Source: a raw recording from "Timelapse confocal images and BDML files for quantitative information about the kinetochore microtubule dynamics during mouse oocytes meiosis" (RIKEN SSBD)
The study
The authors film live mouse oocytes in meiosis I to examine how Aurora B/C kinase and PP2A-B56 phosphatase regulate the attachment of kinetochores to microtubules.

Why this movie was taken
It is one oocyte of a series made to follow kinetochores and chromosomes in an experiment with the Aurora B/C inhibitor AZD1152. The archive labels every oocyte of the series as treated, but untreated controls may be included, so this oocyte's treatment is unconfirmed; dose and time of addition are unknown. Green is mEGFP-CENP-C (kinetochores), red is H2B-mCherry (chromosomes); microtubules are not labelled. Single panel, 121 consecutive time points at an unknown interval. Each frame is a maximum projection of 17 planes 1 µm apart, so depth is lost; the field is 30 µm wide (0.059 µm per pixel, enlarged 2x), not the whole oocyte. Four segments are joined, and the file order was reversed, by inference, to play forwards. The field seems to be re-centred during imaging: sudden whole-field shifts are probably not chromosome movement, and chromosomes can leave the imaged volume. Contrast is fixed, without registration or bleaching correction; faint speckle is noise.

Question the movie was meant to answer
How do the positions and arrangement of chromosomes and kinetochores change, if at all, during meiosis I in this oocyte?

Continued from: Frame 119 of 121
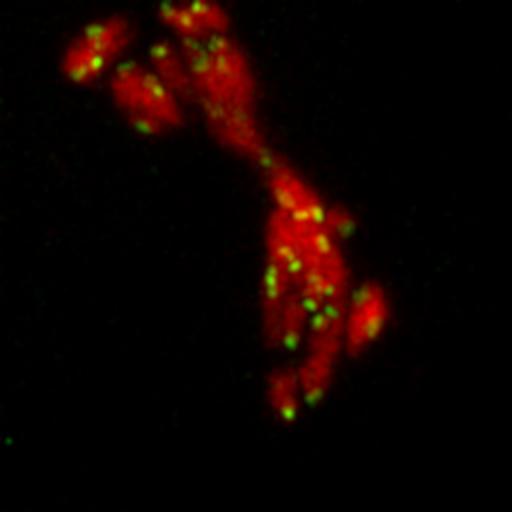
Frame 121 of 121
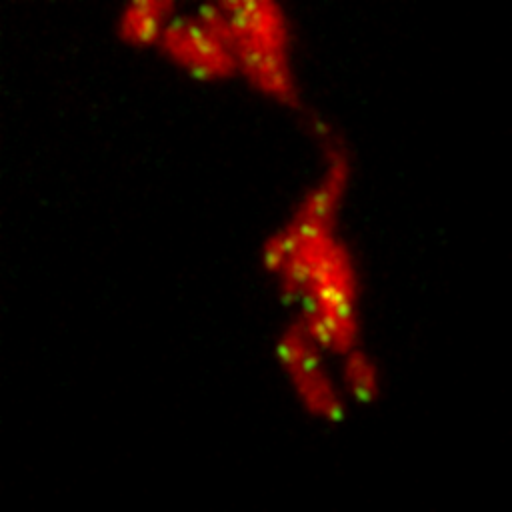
The oocyte continues anaphase I, its two chromosome masses drawing apart while chromatin still links them at the end of the movie. Chromosomes at the outer ends of the masses move a further 2-3 µm apart relative to each other, and the short waist lengthens into a bridge about 5 µm long. H2B there becomes very faint around a CENP-C focus that belongs clearly to neither mass, supporting a lagging or entangled chromosome pulled toward both poles. The bridge also bends, so the masses are probably turning as they part.

Several CENP-C foci remain as close pairs, as expected if protected centromeric cohesin keeps sisters together. Within the lower mass, one body has CENP-C toward both ends, either an unsplit bivalent or overlapping homologs. A compact outlier beside this mass probably now overlaps it.

Overall, bivalents became stretched and mostly aligned, but stragglers persisted and segregation was disordered. The movie ends before completed separation or a polar body is seen, and treatment remains undecided.

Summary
Meiosis I separates homologs by attaching each bivalent's kinetochores to opposite poles while crossovers and arm cohesion resist the pull, then releasing that cohesion. At frame 1 the oocyte was probably still in or just leaving prophase arrest, with diffuse chromatin and clustered centromeres. It condensed its chromosomes abruptly at frames 7-10, and bivalents separated and spread, probably around a growing microtubule ball, by frames 25-33. A shared axis emerged near frame 41. Between frames 45 and 58 several bivalents stretched along it, including an arched one whose kinetochores parted from 2.7 to 4.5 µm, while their positions remained fluid. All 20 bivalents were countable at frame 53. A loose plate formed from about frame 67 and became nearly continuous by frame 89, but about five bivalents still lay off it at frame 114. Anaphase probably began by frame 115, through separase cutting arm cohesin, and two masses were distinct by frame 117. At frame 121 chromatin still bridged them. Microtubules, forces and enzymes were inferred, not imaged.

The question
The movie answers the question partly. Arrangement clearly changes: a clustered prophase nucleus (frame 1) becomes scattered bivalents (frames 37-55), then a plate of parallel, stretched bivalents with opposing kinetochore rows (frames 74-89), then two linked masses (frames 117-121). In mouse oocytes a chromosome belt normally forms before homologs stretch [PMC12457643]; here several stretched before any clear belt or plate, though projection could hide a belt. Several bivalents kept both kinetochores on one side or left the row (frames 74, 97, 112), and segregation was disordered. Attachment correctness stays uncertain because microtubules are unlabelled, depth is projected and some bivalents left the field. Persistent errors fit Aurora B/C inhibition. One other oocyte of the series made a tight plate and divided cleanly, while another also divided through a chromatin bridge, so disorder is not universal, but none of their treatments is confirmed.

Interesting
1. A bivalent apparently crosses the plate, kinetochores leading (frames 87-97), and another may have done so at frames 65-69. Both homologs may be attached to one pole. I am moderately sure of the later crossing and less of the earlier, since identity is lost in the crowd, and less sure of the attachment. Fast 3D tracking with labelled microtubules, then fixation after cold treatment, would test both.

2. A CENP-C focus sits in the thinning anaphase bridge (frames 119-121), and one body in the lower mass has CENP-C toward both ends. Some kinetochores may bind both poles, or homologs may remain linked by cohesin or DNA entanglement. I am confident of the bridge, not its cause. Imaging REC8 and microtubules, and cutting the bridge by laser, could separate these.

3. The plate axis swings about 35° and then about 45° back (frames 104-112), and the distant straggler turns with it. The whole spindle or oocyte probably rotates, perhaps through actin or poorly anchored poles. I am fairly sure of the swing. Labelled poles and actin disruption, compared between AZD1152-treated and control oocytes, would test the cause.

